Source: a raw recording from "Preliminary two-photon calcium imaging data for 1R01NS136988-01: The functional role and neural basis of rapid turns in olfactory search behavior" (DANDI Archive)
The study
In the fruit fly's central complex, GLNO neurons relay self-motion information through the paired noduli to the EPG compass neurons, which track heading. The authors image left and right GLNO neurons in tethered flying flies during mechanical or visual stimulation simulating rotation at different speeds, to ask how mechanosensation contributes to estimating self-rotation during rapid flight turns (saccades).

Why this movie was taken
It is one recording of many, not chosen for what it shows, from a mechanosensory-stimulation session. The fly is a 3-day-old female Drosophila (sub-01; UAS-GCaMP7f;UAS-tdTomato x Gal4-R76E11). Left panel: GCaMP7f, brighter with calcium. Right panel: tdTomato, an activity-independent reference, same field. Channels were assigned from their dynamics because the file's labels appear swapped. The two noduli lie one above the other; which is the fly's left is not stated, and the picture may be rotated or mirrored. The clip covers 59.69 s in 157 frames, about 0.38 s apart, each averaging 6 raw frames (about 15.7 per s), so faster changes are blurred. It is an excerpt (raw frames 876-1817 of 2353), background-subtracted and smoothed, with fixed contrast per panel and no motion or bleaching correction. Stimulus times, wing movements and scale are not given.

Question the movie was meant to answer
Does GLNO calcium in each nodulus change during a mechanosensory-stimulation flight session, and if so when and on which side, relative to the tdTomato reference?

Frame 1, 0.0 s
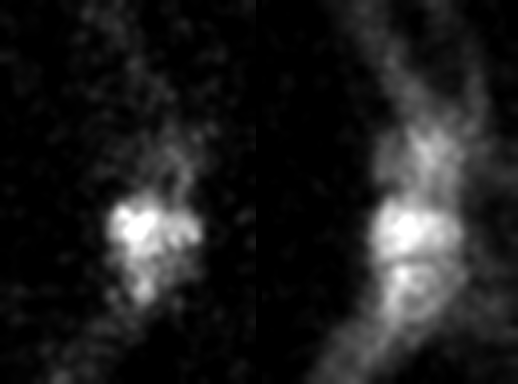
GLNO neurons carry self-motion signals into the paired noduli, small midline compartments of the fly's central complex. Each one collects input in the gall and lateral accessory lobe and sends its output to the dorsal nodulus of the same side (PMC6283239), where it contacts PEN neurons (PMC9477501). PEN activity in the two noduli differs as a walking fly turns, and PEN cells shift the EPG heading bump around the ellipsoid body (PMC5440168). An imbalance between left and right GLNO terminals could therefore signal rotation. The experiment asks whether mechanosensory drive, perhaps from the antennae or other sensors of airflow and body motion, changes that balance.

At the start the two noduli are unequally active. tdTomato shows two swellings joined at a narrow waist, each continuous with its own fibre bundle, so these are probably the two noduli. The lower one is itself divided by a thin dark cleft into a main compartment and a smaller lobe. GCaMP7f is strong in the lower nodulus, including the lobe, and weak in the upper one and in both fibre bundles. The lower nodulus is also brighter in tdTomato, by about 1.6-fold, so part of the difference reflects expression or focal depth. The GCaMP7f imbalance is steeper, nearly fourfold, which suggests higher calcium in the lower terminals. One frame cannot tell whether this is resting tone or a response under way, and the fly's left and right remain unassigned.

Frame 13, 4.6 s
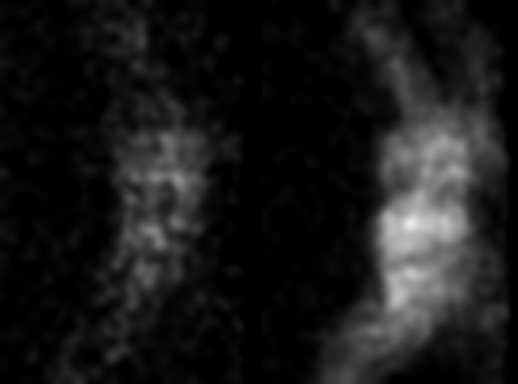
GLNO terminals swing between high and low calcium within seconds, so the opening brightness was a transient state rather than a fixed resting tone. The lower nodulus, main compartment and small lobe together, loses more than half its GCaMP7f signal by 1.5 s, peaks again at 2.7 s and stays high to 3.4 s, then dims through 3.8 s to a weak, patchy level now. The upper nodulus does the reverse, brightening for a single frame at 1.5 s and matching or slightly exceeding the lower one now. Because the small lobe follows the main lower compartment, both are probably parts of one nodulus.

Seesawing would suit turn-related drive that excites one side's GLNO neurons while releasing or inhibiting the other's, though stimulus and steering are unknown.

tdTomato in the lower nodulus also dips at 1.5 s and again from 4.2 s, by about 15%, in step with GCaMP7f. That pattern suggests some GCaMP7f light reaches the reference channel. A change this small cannot account for a roughly two-thirds fall in GCaMP7f, so the swing mainly reflects calcium.

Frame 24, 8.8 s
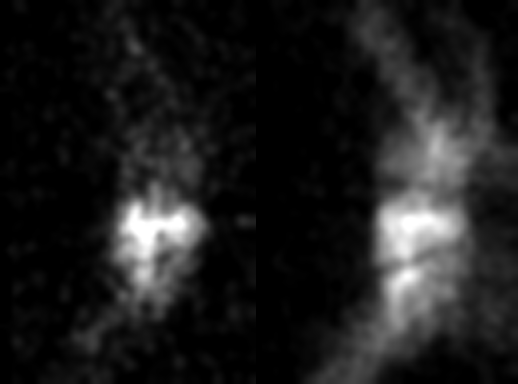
The two noduli trade places in a full cycle, and this strongly supports reading them as opponent left and right GLNO channels. Calcium rises in the upper nodulus by 5.4 s and stays up until about 7.3 s while the lower one is quiet. By 8.0 s both are weak and nearly equal. The lower nodulus then surges, and at 8.8 s it is stronger than the upper one was at its height, while the upper falls close to background.

Both terminal fields pass through a low, balanced state before dominance flips, as expected if a rotation-related drive crosses zero and reverses. Inhibition between the sides could sharpen this, but the movie does not test it. Sustained firing or repeated bursts probably hold up the two-second plateau, since GCaMP7f normally decays faster than that.

tdTomato keeps both noduli in place. It brightens somewhat in the lower nodulus at 8.8 s, so a small focus shift or bleed-through may contribute, but the GCaMP7f reversal is far larger.

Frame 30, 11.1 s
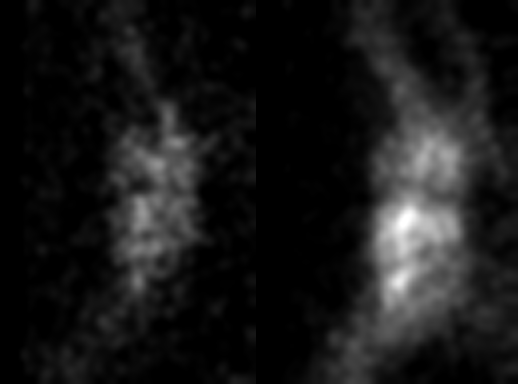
Both noduli are now active together, so the left and right GLNO populations are not locked in a strict seesaw. The lower nodulus still holds high calcium alone at 9.2 s. By 9.6 s the upper terminals have brightened about threefold, within one frame, while the lower ones stay active, and both remain bright at 9.9 s. The upper nodulus then fades first, leaving the lower one ahead at 10.3 and 10.7 s, and by 11.1 s both are weak and nearly equal.

A drive shared by both sides, such as a change in flight effort or airflow, could add to a turn-related difference. Leftover signal in the lower terminals does not explain the overlap, since GCaMP7f loses half its response in about 0.3 s in fly neurons (PMC10060165) and the lower signal instead holds and rises slightly at 9.9 s. Alternation faster than the frame averaging could still blur together.

tdTomato keeps both noduli visible at 11.1 s. In the lower one it dims by about a tenth, against a halving of GCaMP7f, so the joint fall mainly reflects declining calcium.

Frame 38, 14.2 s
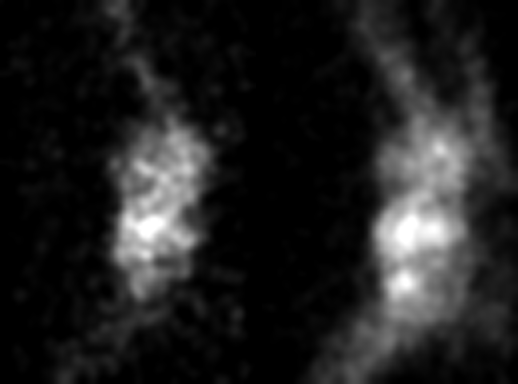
The two GLNO populations fire in turn, lower then upper, and then rise together. Calcium bottoms out in the lower nodulus at 11.5 s and is modest in the upper one. The lower terminals climb over the next 0.8 s to a peak at 12.2 s while the upper ones gain little, then fade through 12.6 and 13.0 s. At 13.4 s the upper terminals brighten and take the lead, and both are somewhat weaker at 13.8 s. The lower decline takes more than a second, longer than GCaMP7f clearance alone would need, so firing probably tapered off rather than stopping at once.

By 14.2 s, one frame later, both noduli brighten together, the lower most. Because the lower terminals were dim just before, leftover calcium cannot explain this overlap, which strengthens the case for shared drive, though alternation faster than the frame averaging remains possible.

tdTomato in the lower nodulus also rises at 12.2 and 14.2 s and dips at 11.5 and 13.8 s, but far less than GCaMP7f. Bleed-through, with some movement, may therefore inflate these swings, and the exact balance between sides is uncertain.

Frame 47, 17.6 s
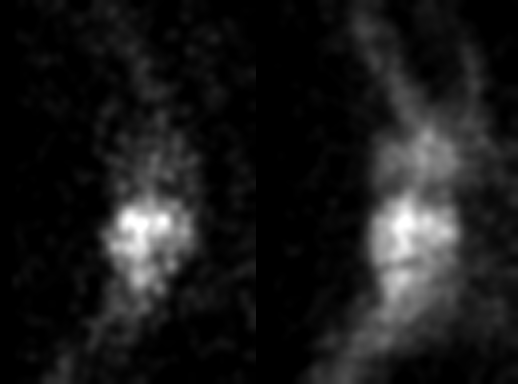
Both GLNO populations are active together in two bouts, separated by a dip, and then split sharply in favour of the lower nodulus. From 14.2 to 14.9 s both terminal fields are bright with the lower ahead. The lower loses signal by 15.3 s, leaving the upper in the lead, and at 15.7 s both have dimmed. They recover through 16.1 and 16.5 s, with the lower overtaking, and remain nearly matched at 16.8 s. Rising together again after a dip argues further against residual calcium and for drive reaching both sides, though rapid alternation could still blur together.

The lower terminals surge at 17.2 s as the upper ones fall, and by 17.6 s the upper signal is close to background while the lower stays high. Losing its drive could by itself let the upper signal fall within this 0.8 s, so inhibition from the other side is possible but not required. Downstream PEN neurons would probably receive a stronger left-right difference now than during the shared phase.

tdTomato dims by about a fifth in the upper nodulus but stays clearly visible, so the much deeper fall in GCaMP7f mainly reflects calcium.

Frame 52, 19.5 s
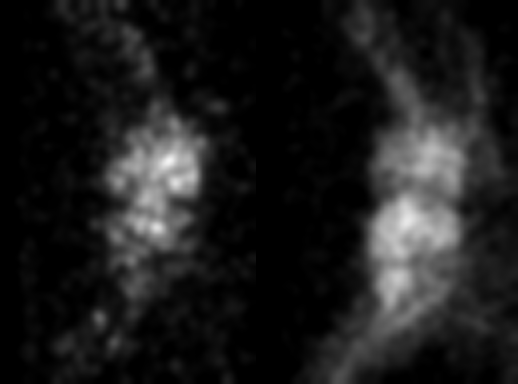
The balance between the GLNO populations reverses again, with the lower nodulus losing much of its calcium before the upper one becomes active. The lower terminals hold high calcium alone through 18.0 s and lose about half of the signal above background by 18.4 s, while the upper ones are still quiet. At 18.7 s the two are weak and nearly equal, the upper already rising, and the upper nodulus then brightens through 19.1 s and leads at 19.5 s.

This repeats the low crossover seen near 8 s. Because the lower signal is well into its fall before the upper visibly rises, and falls no faster than GCaMP7f clears by itself, withdrawal of drive explains it more simply than inhibition from active upper terminals, although indicator lag and frame averaging could hide early upper firing.

The lower nodulus also partly recovers by 19.1 to 19.5 s, so this is not pure opposition; a shared drive weighted toward the upper side probably fits better. tdTomato stays strong in the lower nodulus during its calcium drop and does not brighten with the partial recovery, so both mainly reflect calcium. It brightens modestly in the upper nodulus by 19.5 s, so the upper's gain may be slightly inflated.

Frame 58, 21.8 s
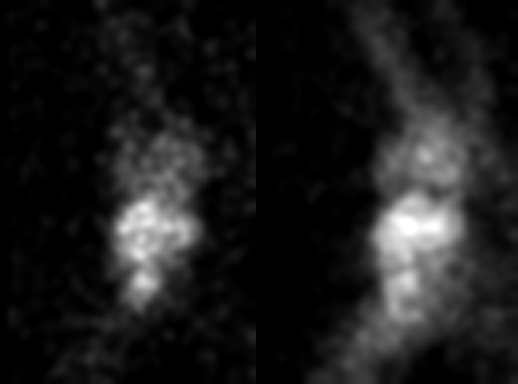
The GLNO populations return to opponent behaviour: the brief shared activity resolves into an upper-only phase, then dominance flips to the lower nodulus. Lower-terminal calcium fades at 19.9 s and is near background by 20.3 s, while the upper terminals stay active through 20.7 s. The upper signal then drops within about one frame, leaving both sides weak and nearly equal at 21.0 s. The lower terminals lead by 21.4 s and are strong at 21.8 s, with a faint upper signal remaining.

This is another reversal through a low balanced state, as near 8 and 18.7 s. The upper fall precedes most of the lower rise, so a rotation-related drive waning and then reversing fits without requiring inhibition between sides. The small lower lobe brightens along with the main lower compartment, supporting their assignment to one nodulus.

tdTomato remains strong in the lower nodulus while its GCaMP7f is nearly absent, so that silence reflects low calcium. Its brightening at 21.8 s means focus shift or bleed-through may inflate the final surge.

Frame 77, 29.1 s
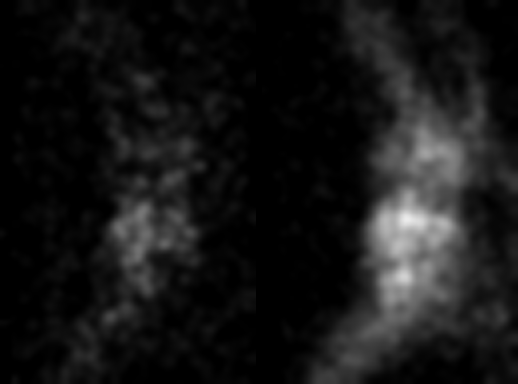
The GLNO populations leave one more shared phase for a period dominated by the lower nodulus, broken midway by a short upper-led bout. From 22.2 to 23.0 s the terminals in both noduli are moderately active. By 23.3 s the upper signal has halved and the lower has surged, and the lower stays high until 25.3 s. At 25.6 and 26.0 s the lead reverses, with upper calcium up and lower calcium down to less than half its earlier height. The lower terminals recover at 26.4 s and dominate again from 26.8 to 28.3 s. By 29.1 s lower calcium has collapsed too, leaving both sides weak and the lower slightly ahead.

Each lower bout, about 2 s and 1.5 s long, outlasts the decay of a single burst, so sustained firing or closely repeated bursts probably maintain it. A rotation-related drive favouring one side but reversing for about a second would fit, and PEN neurons would probably receive a mostly one-sided signal with a brief counter-signal.

tdTomato in the lower nodulus is dimmer at 24.1 s than at 21.8 s despite stronger GCaMP7f, which argues against focus or bleed-through producing this surge. It also remains clear at 29.1 s, so the collapse mainly reflects falling calcium.

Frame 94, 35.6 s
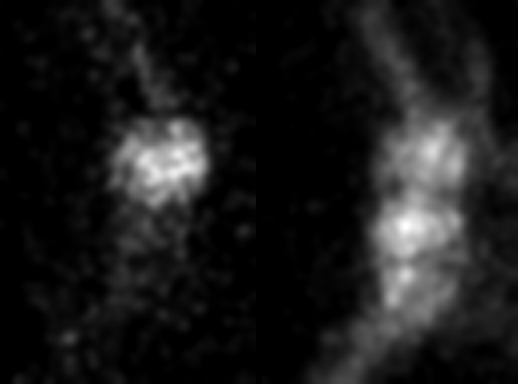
Lower-side dominance gives way to two bouts of upper GLNO activity, separated by a low-activity interval in which the lower terminals show two small rises. Upper-terminal calcium rises by 30.2 s and peaks at 31.4 s while the lower terminals stay near background. By 32.1 s the upper signal has collapsed and the lower leads modestly. Both are quiet at 32.9 s, the lower brightens to a moderate level at 33.7 s and fades, and both are weak again by 34.4 s. The upper nodulus then surges at 35.2 s and reaches its highest level in this interval at 35.6 s, with the lower almost silent.

The rotation-related drive therefore was probably weak, and at times slightly toward the lower side, before returning strongly on the upper side. GCaMP7f also reveals the fibre entering the upper nodulus at 35.6 s, consistent with calcium rising in the axons supplying these terminals.

tdTomato brightens in the upper nodulus at 35.6 s, so bleed-through or focus may add a little. It stays strong in the lower one, so the silence there reflects low calcium.

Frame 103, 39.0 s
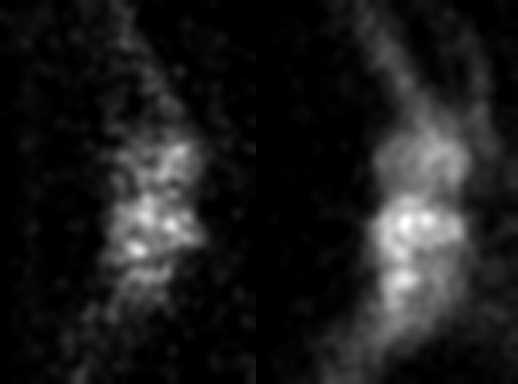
The upper GLNO terminals stay active alone for about two seconds, then both populations are recruited together and the lead passes to the lower nodulus. Upper-terminal calcium declines from 35.6 to 36.7 s, recovers most of its height at 37.5 s and fades again by 37.9 s, with the lower side weak throughout. This waxing and waning suggests repeated bursts, at least in this bout, rather than one steady discharge.

By 38.3 s, one frame later, both noduli brighten together, the upper still ahead. The lower is slightly ahead at 38.6 s, and by 39.0 s the upper has faded while the lower stays active and leads. Here dominance changes through a shared active state, unlike the earlier low crossovers, so a drive common to both sides was probably added as the rotation-related bias shifted.

At the joint onset tdTomato dims slightly in the upper nodulus while GCaMP7f rises there, which supports a real calcium gain. In the lower one it brightens by about a tenth, far less than the near-tripling of GCaMP7f, so bleed-through or focus may add only a little. At 39.0 s it dims in the upper and brightens in the lower, so the final handover may be somewhat exaggerated.

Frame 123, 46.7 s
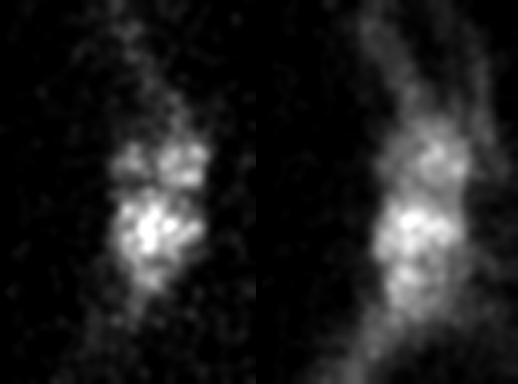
The lower GLNO population fires in repeated bouts, interrupted first by a pause on both sides and then by an upper bout, before both populations become active together. Lower-terminal calcium is high at 40.2 s, low at 41.7 s with the upper side also quiet, and high again at 42.9 s. Dominance reverses to the upper nodulus at 44.0 s and back to the lower by 45.5 s. The pause shows that lower activity can stop and resume without an upper bout being evident, so rotation-related drive probably waned rather than reversed, though brief events could be missed between these moments.

At 46.7 s the lower terminals remain strong while the upper ones have been recruited, as if shared drive joined a lower-side bias. Faint GCaMP7f in the lower fibre accompanies the lower-only bouts, and the upper fibre shows when its nodulus is active, supporting separate inputs.

tdTomato dims in the upper nodulus at 42.9 s, so movement may deepen that silence, but it changes far less than GCaMP7f across the reversals.

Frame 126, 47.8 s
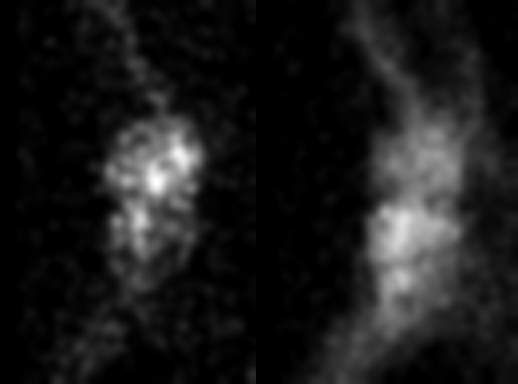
The lead switches abruptly from the lower to the upper GLNO population, with no quiet, balanced state in between. The shared phase ends first: upper-terminal calcium holds through 47.1 s and drops sharply by 47.4 s, while the lower terminals stay strongly active and decline only a little. By 47.8 s, one frame later, the upper terminals have surged across their nodulus and the lower ones, including the small lobe, have lost about half of their signal.

The upper population was therefore recruited anew rather than carrying over activity from 46.7 s. The lower drop is about what GCaMP7f clearance gives in one frame if firing simply stops, so the remaining lower signal does not require shared drive, nor does the fall require inhibition. A rapid reversal of rotation-related drive fits, perhaps during a fast turn, though no steering record confirms it.

tdTomato in the upper nodulus barely brightens with the surge, which supports a real calcium rise. It dims in the lower nodulus, so bleed-through, movement or focus may exaggerate the fall there.

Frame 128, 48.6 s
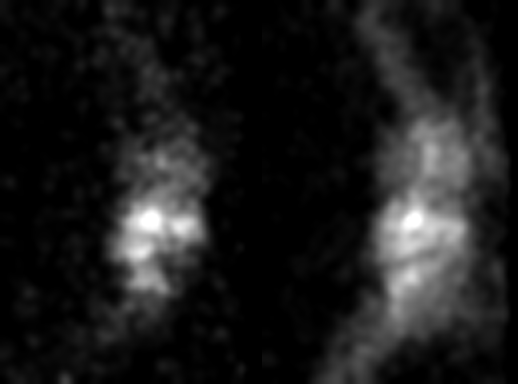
The upper GLNO bout proves brief: within about 0.8 s of its peak, the lead returns to the lower population. At 48.2 s upper-terminal calcium has already fallen while the lower terminals have partly recovered, leaving both moderately active and nearly equal. By 48.6 s the lower nodulus, including its small lobe, has surged and the upper retains only a weak signal.

The rising lower signal must reflect renewed firing, whereas the fading upper signal could be clearance and indicator decay after a short burst, so their overlap need not mean shared drive. The switch at 47.8 s now looks like a short interruption of lower-side dominance rather than a lasting reversal. A quick counter-turn or brief mechanical stimulus could produce this, but neither is recorded.

tdTomato also brightens in the lower nodulus, with a hot spot matching the strongest GCaMP7f signal, so movement, focus or bleed-through probably inflates that peak. The upper nodulus stays visible in tdTomato, so its fall mainly reflects calcium.

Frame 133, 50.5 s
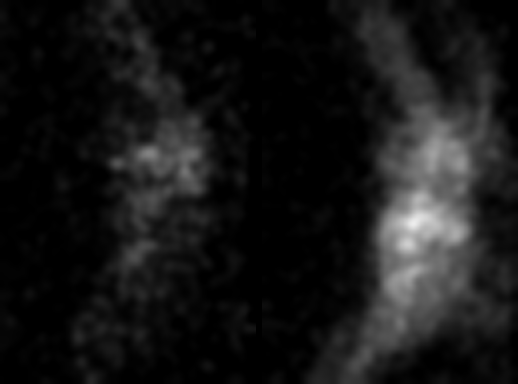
The lower GLNO population winds down, the upper one answers with a single brief burst, and the system then falls to a quiet, nearly balanced state. Lower-terminal calcium falls in steps through 49.0 and 49.4 s and is weak by 49.7 s. This decline is slower than GCaMP7f clearance alone, so lower firing probably tapered off. It begins before the upper terminals brighten, so upper activity need not have started the lower side's decline.

At 49.7 s the upper nodulus doubles its signal, most in a few spots, reaching a level comparable to several earlier upper bouts, but it holds for only about one frame. It fades through 50.1 s, and by 50.5 s it leads only slightly over a silent lower side. The burst was short rather than weak, as if rotation-related drive crossed briefly to the upper side and then lapsed.

tdTomato in the lower nodulus dims by about a tenth after 48.6 s but stays strong, so the lasting fall reflects calcium. In the upper nodulus it changes little between 49.7 and 50.1 s and dims slightly by 50.5 s, a much smaller change than the GCaMP7f fade.

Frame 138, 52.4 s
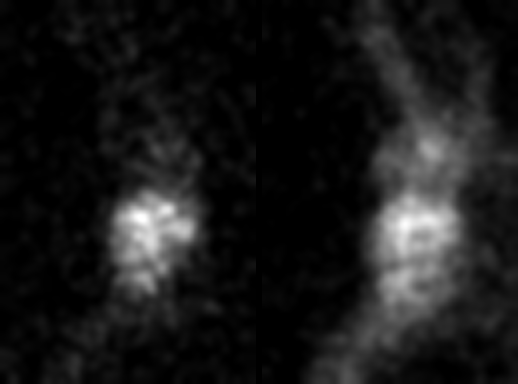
The GLNO system rests in a quiet, nearly balanced state for about another second, then the lower population restarts and builds up alone. Through 50.9 and 51.3 s both terminal fields carry little calcium, the upper slightly ahead. By 51.7 s the lower terminals are moderately active, and they climb further at 52.0 and 52.4 s, with the small lobe joining in, while the upper signal sinks close to background.

This rise spreads over about a second, unlike earlier surges completed within roughly one frame. GCaMP7f rises faster than this, so firing probably continued or intensified, as if rotation-related drive grew gradually toward the lower side. The upper terminals had been only weakly active beforehand, so rebound from strong upper-side inhibition is an unlikely trigger, though inhibition could still deepen the final upper silence.

tdTomato in the lower nodulus is strong throughout the pause and brightens by about a tenth during the rise, against a roughly fourfold gain in GCaMP7f, so bleed-through or focus may add a little but the surge mainly reflects calcium. It dims somewhat in the upper nodulus by 52.4 s, so the small upper fall may be exaggerated.

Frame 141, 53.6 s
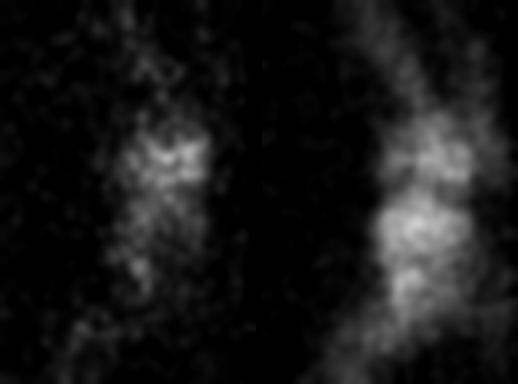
The lead passes from the lower to the upper GLNO population in a fast handover. At 52.8 s the lower terminals are still strongly active but just past their peak, while the upper ones have begun to brighten faintly. By 53.2 s, one frame later, lower calcium has halved and upper calcium has doubled, so the upper already leads. At 53.6 s the upper holds steady and the lower has sunk a little further, with a weak signal left in it and its small lobe.

The upper rise requires new firing, whereas the lower fall is about what GCaMP7f clearance gives if firing stops, so the overlap need not mean shared drive. The main changes fall within the same frame, so inhibition from the upper side is neither shown nor excluded. A rotation-related drive reversing within a few tenths of a second would fit.

tdTomato brightens in the upper nodulus and dims somewhat in the lower, each in step with GCaMP7f, so bleed-through, movement or focus probably exaggerates the handover. The lower nodulus remains bright in tdTomato, so its larger GCaMP7f fall mainly reflects calcium.

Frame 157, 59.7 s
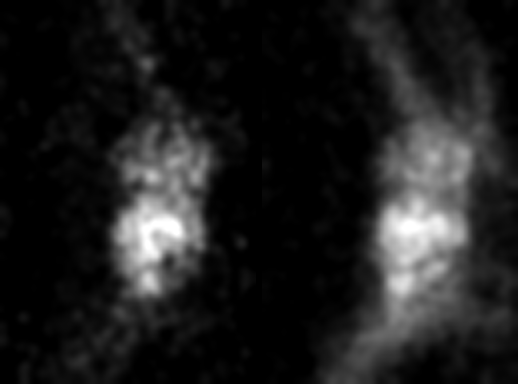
The GLNO populations finish the upper-led bout, pass through a quiet, nearly balanced state, then run through lower-only, shared and upper-led activity, ending with a strong lower surge. Upper calcium peaks at 53.9 s, the lower rises briefly at 54.3 s, and both decline to their weakest at 55.5 s. The lower terminals are active alone from 55.9 to 56.6 s and fade by 57.0 s. At 57.4 s both populations brighten together within one frame, the upper more than doubling. Both stay active at 57.8 s, the upper leads at 58.2 and 58.5 s as the lower fades, and at 59.3 s the lead has flipped to a surging lower nodulus with the upper weak. By 59.7 s the lower is near its highest level and the upper is recruited again. Because the lower terminals were weak just before 57.4 s, leftover calcium cannot explain that joint onset, so drive common to both sides probably combines with a shifting turn-related bias.

tdTomato also brightens at the end, most in the lower nodulus, so bleed-through, focus or movement may inflate that peak, but its rise is much smaller.

Across the clip, each nodulus repeatedly changes calcium, often in alternation but sometimes together. Without stimulus or steering records, mechanosensory drive, self-generated turning and visual input cannot be separated.

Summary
GLNO neurons bring self-motion signals to the noduli, each cell serving the nodulus of its own side (PMC6283239). They contact PEN neurons (PMC9477501), which help shift the EPG heading bump and whose activity flips between the noduli as walking flies turn (PMC5440168), so a left-right GLNO imbalance can signal rotation.

In this movie, GLNO calcium never settled on one side. The lower nodulus led at 0.0 s, the upper from about 5.0 to 7.7 s, and the lower again from 8.4 s. Several reversals crossed a quiet, nearly balanced state (8.0, 18.7, 21.0 s), as if one side's drive waned before the other's grew. Both populations were active together at 9.6-9.9 s, for much of 14.2-16.8 s with a dip at 15.7 s, and again at 38.3, 46.3-47.1, 57.4 and 59.7 s, so they are not a strict seesaw. The lower side dominated from 23.3 to 25.3 s and from 26.8 to 28.3 s, with an upper-led bout at 25.6-26.0 s between. Upper-only bouts came at 31.4 and 35.6 s, and brief upper bursts interrupted or followed lower activity at 47.8 and 49.7 s. A rotation-related bias added to a shared drive would probably explain both patterns.

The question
The movie answers this partly. GLNO calcium clearly changes in each nodulus. The upper one is active almost alone at 35.6 s, the lower one dominates at 8.8 and 17.6 s, and both are active at 14.2 s. Over the minute the two sides are only weakly opposed (correlation about -0.3). tdTomato varies by 7-10% against about 45% for GCaMP7f, so most of the swings reflect calcium. It is not a fully independent reference, however: it rises with GCaMP7f in the same nodulus throughout (correlation near 0.87), most where GCaMP7f gains most, which points to bleed-through more than to focus. Dividing by it would somewhat shrink the true responses.

The movie cannot say which nodulus is the fly's left, or whether mechanosensory stimulation caused any response, because stimulus times and wing movements are missing. Another recording of this fly alternates in much the same way, and a fly in a visual-rotation session alternates at a similar pace and more strictly (correlation about -0.8). Alternation alone is therefore no sign of mechanosensory drive. Visual input and self-generated turning remain possible causes.

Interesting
First, the lead changes hands either through a quiet state (18.7, 21.0 s) or through joint activity (38.3-39.0 s). This could mean that turn-related and shared drives vary independently. Joint high activity fills about an eighth of the time in both recordings of this fly but only 1-3% in three other flies, so it may be a trait of this animal or its flight state. I am fairly sure of both patterns but unsure of the cause, since frame averaging could merge fast alternation. Plotting the sum and difference of bleed-through-corrected signals at full frame rate, against wingbeat amplitude and stimulus, would test it.

Second, one side often falls before the other rises (18.0-19.1 s), and the lower side pauses from 40.9 to 42.1 s with the upper quiet throughout. Withdrawal of drive may therefore suffice without cross-inhibition. My confidence is moderate. Silencing one side's GLNO neurons while imaging the other would test it.

Third, lower calcium more than doubles within one frame at 8.4 s but climbs over about a second at 51.7-52.4 s. These onsets could reflect fast turns versus gradual drift. This is tentative; electrophysiology or faster imaging during controlled rotation speeds would test it.

